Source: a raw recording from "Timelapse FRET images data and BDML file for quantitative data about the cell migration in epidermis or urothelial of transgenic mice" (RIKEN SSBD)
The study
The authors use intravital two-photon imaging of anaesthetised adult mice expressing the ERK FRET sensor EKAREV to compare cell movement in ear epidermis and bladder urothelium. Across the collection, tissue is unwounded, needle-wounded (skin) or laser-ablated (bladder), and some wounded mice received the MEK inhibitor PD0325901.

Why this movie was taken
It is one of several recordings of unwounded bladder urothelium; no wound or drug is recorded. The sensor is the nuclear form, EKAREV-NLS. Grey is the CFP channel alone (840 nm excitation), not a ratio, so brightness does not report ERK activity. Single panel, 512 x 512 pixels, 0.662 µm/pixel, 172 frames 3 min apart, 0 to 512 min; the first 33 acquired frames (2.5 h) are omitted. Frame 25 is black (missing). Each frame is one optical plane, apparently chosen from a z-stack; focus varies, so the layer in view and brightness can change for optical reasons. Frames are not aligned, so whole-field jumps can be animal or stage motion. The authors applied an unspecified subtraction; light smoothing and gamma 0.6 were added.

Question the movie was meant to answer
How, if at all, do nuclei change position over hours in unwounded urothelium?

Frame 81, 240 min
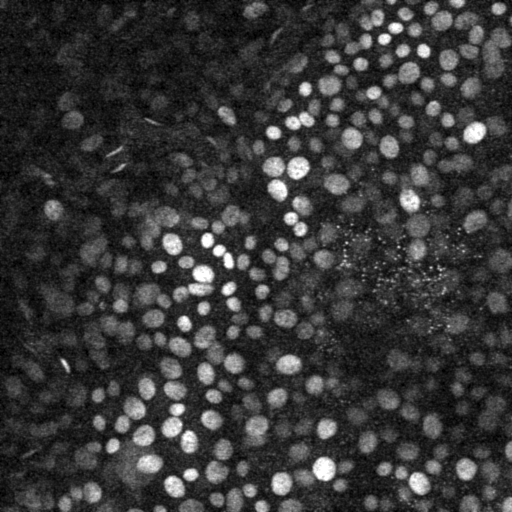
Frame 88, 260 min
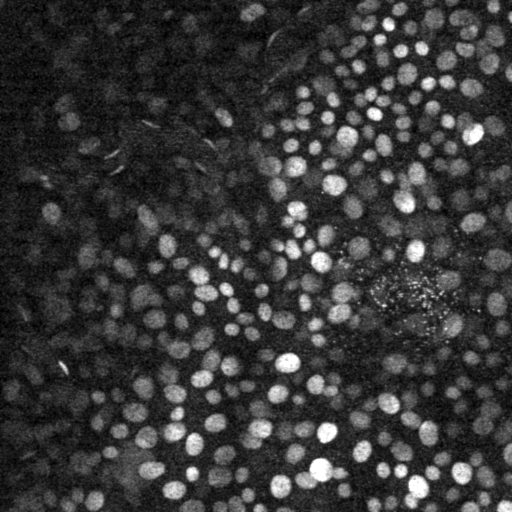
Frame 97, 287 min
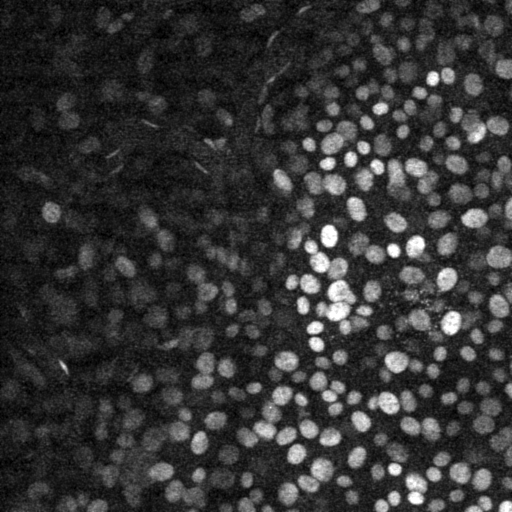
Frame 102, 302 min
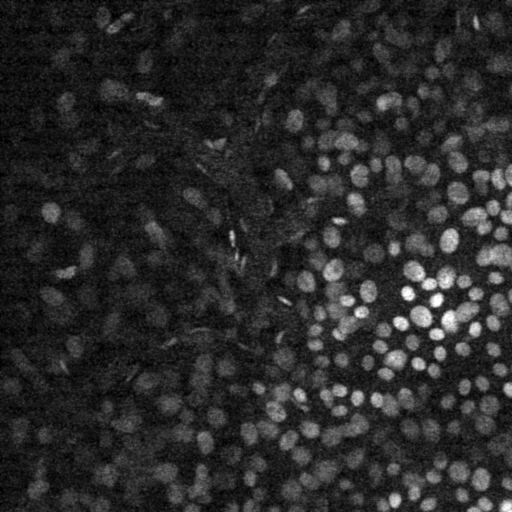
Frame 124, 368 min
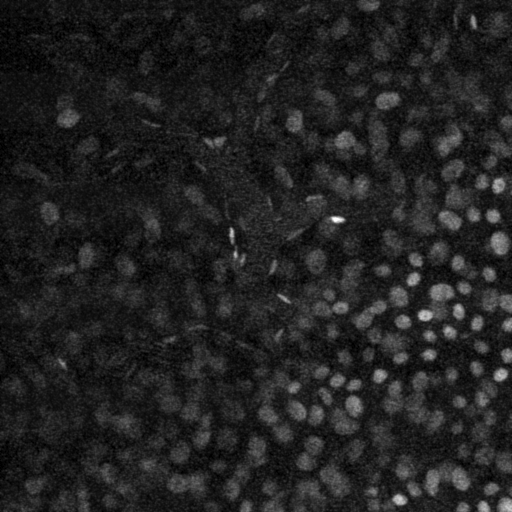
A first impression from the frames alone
A patch of unwounded urothelium slides as a group past still connective tissue. From 302 to 368 min, small (probably basal) and larger nuclei travelled together by 13-20 µm, steadily at about 0.2-0.3 µm/min. A slender stromal nucleus about 50 µm away held within about 2 µm. The background records no wound or drug, and in other work adult urothelium is normally quiescent. The patch did not move rigidly: gaps between some nuclei widened and one row veered off. Two readings remain: spontaneous collective migration over the basement membrane, or a loose epithelium-stroma interface sheared by slow filling or relaxation of the bladder. The section deepened during the same period, so a tilted sheet may add apparent motion.

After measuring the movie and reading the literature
Unwounded bladder lining glides over fixed tissue beneath
In one recording of an uninjured, anaesthetised mouse bladder, groups of lining cells slid 12–15 micrometres in about an hour past connective tissue that stayed put, in different directions; gliding of this lining is already described by reviews of what is probably the dataset's own paper.

What could not be tested comes first. There is one plane and one channel, so the stroma directly beneath the patch was out of view during the event, and nothing here reports force, ERK activity or bladder pressure. Slip past still stroma is one event in one movie.

The event is real in the pixels. The bladder lining is a layered epithelium on connective tissue. With frames registered to stroma, 24 of 24 tracked patch nuclei moved more than 5 µm in a common direction, median 15.4 µm in 66 min, almost linear in time. The stromal area moved 0.3 µm, partly by construction; four of four slender stromal landmarks shifted 2–5 µm or less without registration. Some nuclei about 20 µm from a landmark moved 8–14 µm, others close to it hardly moved.

The motion was not one sheet. A group above (15 of 15) went up and one below (19 of 20) went right, 145° from the patch. These boxes were drawn after seeing the map; 56 of the 72 remaining tracks also moved, with little common direction. Tile correlation shows the same broad flow.

Could excerpting one plane have produced it? Abrupt plane changes gave median relative shifts of 0.9–1.9 µm, though one tenth of nuclei exceeded 5.2 µm in the largest. These controls are at other times and depths. A plane effect may add a few micrometres but is unlikely to give a steady 12–15, and the patch moved against the receding epithelial edge. The authors' subtraction should not move nuclei relative to stroma within a frame (inference).

The driver is undecided. One linear strain predicts only 24% of the variance, but a smooth fourth-order deformation predicts 50%. Motion rose through the movie as the plane changed, and one window of another bladder was 91% linear strain. This group's earlier protocol used distension and suction. Uneven passive shear is at least as credible as active migration.

Both other nuclear-sensor movies show smaller coherent relative motion; opposed groups recurred mainly in one window of one of them. Slip against stroma could not be scored in any, and there was no skin control.

The core finding is already in print: reviews say urothelium, unlike epidermis, can glide over interstitial tissue and moves faster than epidermis, citing Sano et al. 2018, probably the source, which I could not open. 'Quiescent' urothelium means rarely dividing, not motionless. Only the opposed streaming is left, and its cause is untested.

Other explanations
1) Passive, non-uniform shear of a loosely attached sheet (filling, relaxation, suction, muscle tone, unfolding). For: preparation, whole-movie rise in motion, 50% of variance predicted by a smooth deformation, linear strain in movie 20170315 frames 1–12. Against: opposed streams, local divergence only -0.06 to 0.07. About 0.6 as main driver, alone or mixed with migration.
2) Apparent motion from a plane moving through a tilted sheet. For: the layer changed and mean brightness fell 65 to 42; at 144→147 10% of nuclei shifted >5.2 µm; the focus-jump controls are at other depths and times than the event. Against: medians of 0.9–1.9 µm, direction opposite to the receding edge, steady single-nucleus tracks. About 0.06 as main cause; it may add a few µm.
3) Tracker hopping between neighbours. For: 158 of 327 seeds rejected; first unregistered tracking noisy. Against: forward–backward checks and tile correlation. About 0.03.
4) Stage or animal drift. Against: same-frame stroma is still and groups move differently. Below 0.01.

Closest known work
Nearest opened: PMC7383902 (passages opened), a review stating that urothelium but not epidermis glides over interstitial tissue. Same phenomenon, discussed for wound healing. Left as new: only the near-opposite directions of adjoining groups in one unwounded bladder. PMC6387119 (section opened): urothelial cells faster than epidermal; 10 µm/h after ablation; slowed by dasatinib, not by MEK inhibitor. Same speed range; opposed streams not mentioned. PMC5112504 (passages opened): the group's bladder set-up; pressure raises internuclear distance by up to 19%; sliding not mentioned in the passages read. PMC12912911 (passages opened): urothelium mitotically quiescent, which concerns division, not movement. PMC7723264 (abstract only): scratched skin. Sano 2018: not opened.

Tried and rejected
Tracking without stromal registration mixed up neighbours (71 tracks); replaced. First landmarks misplaced by the display title offset. In a check the crude 'x<280' region looked mobile (75th percentile 10.2 µm) because it included the lower moving group; the stromal region was then restricted. Stromal references in 20170315 failed twice. Same-depth comparison with frames 145–147 gave NCC only about 0.5 and was not used. Claim that the field fits no smooth strain: withdrawn after the higher-order fit reached 50%. Opposed groups as evidence of active motion in 20170315: rejected, 91% linear strain.

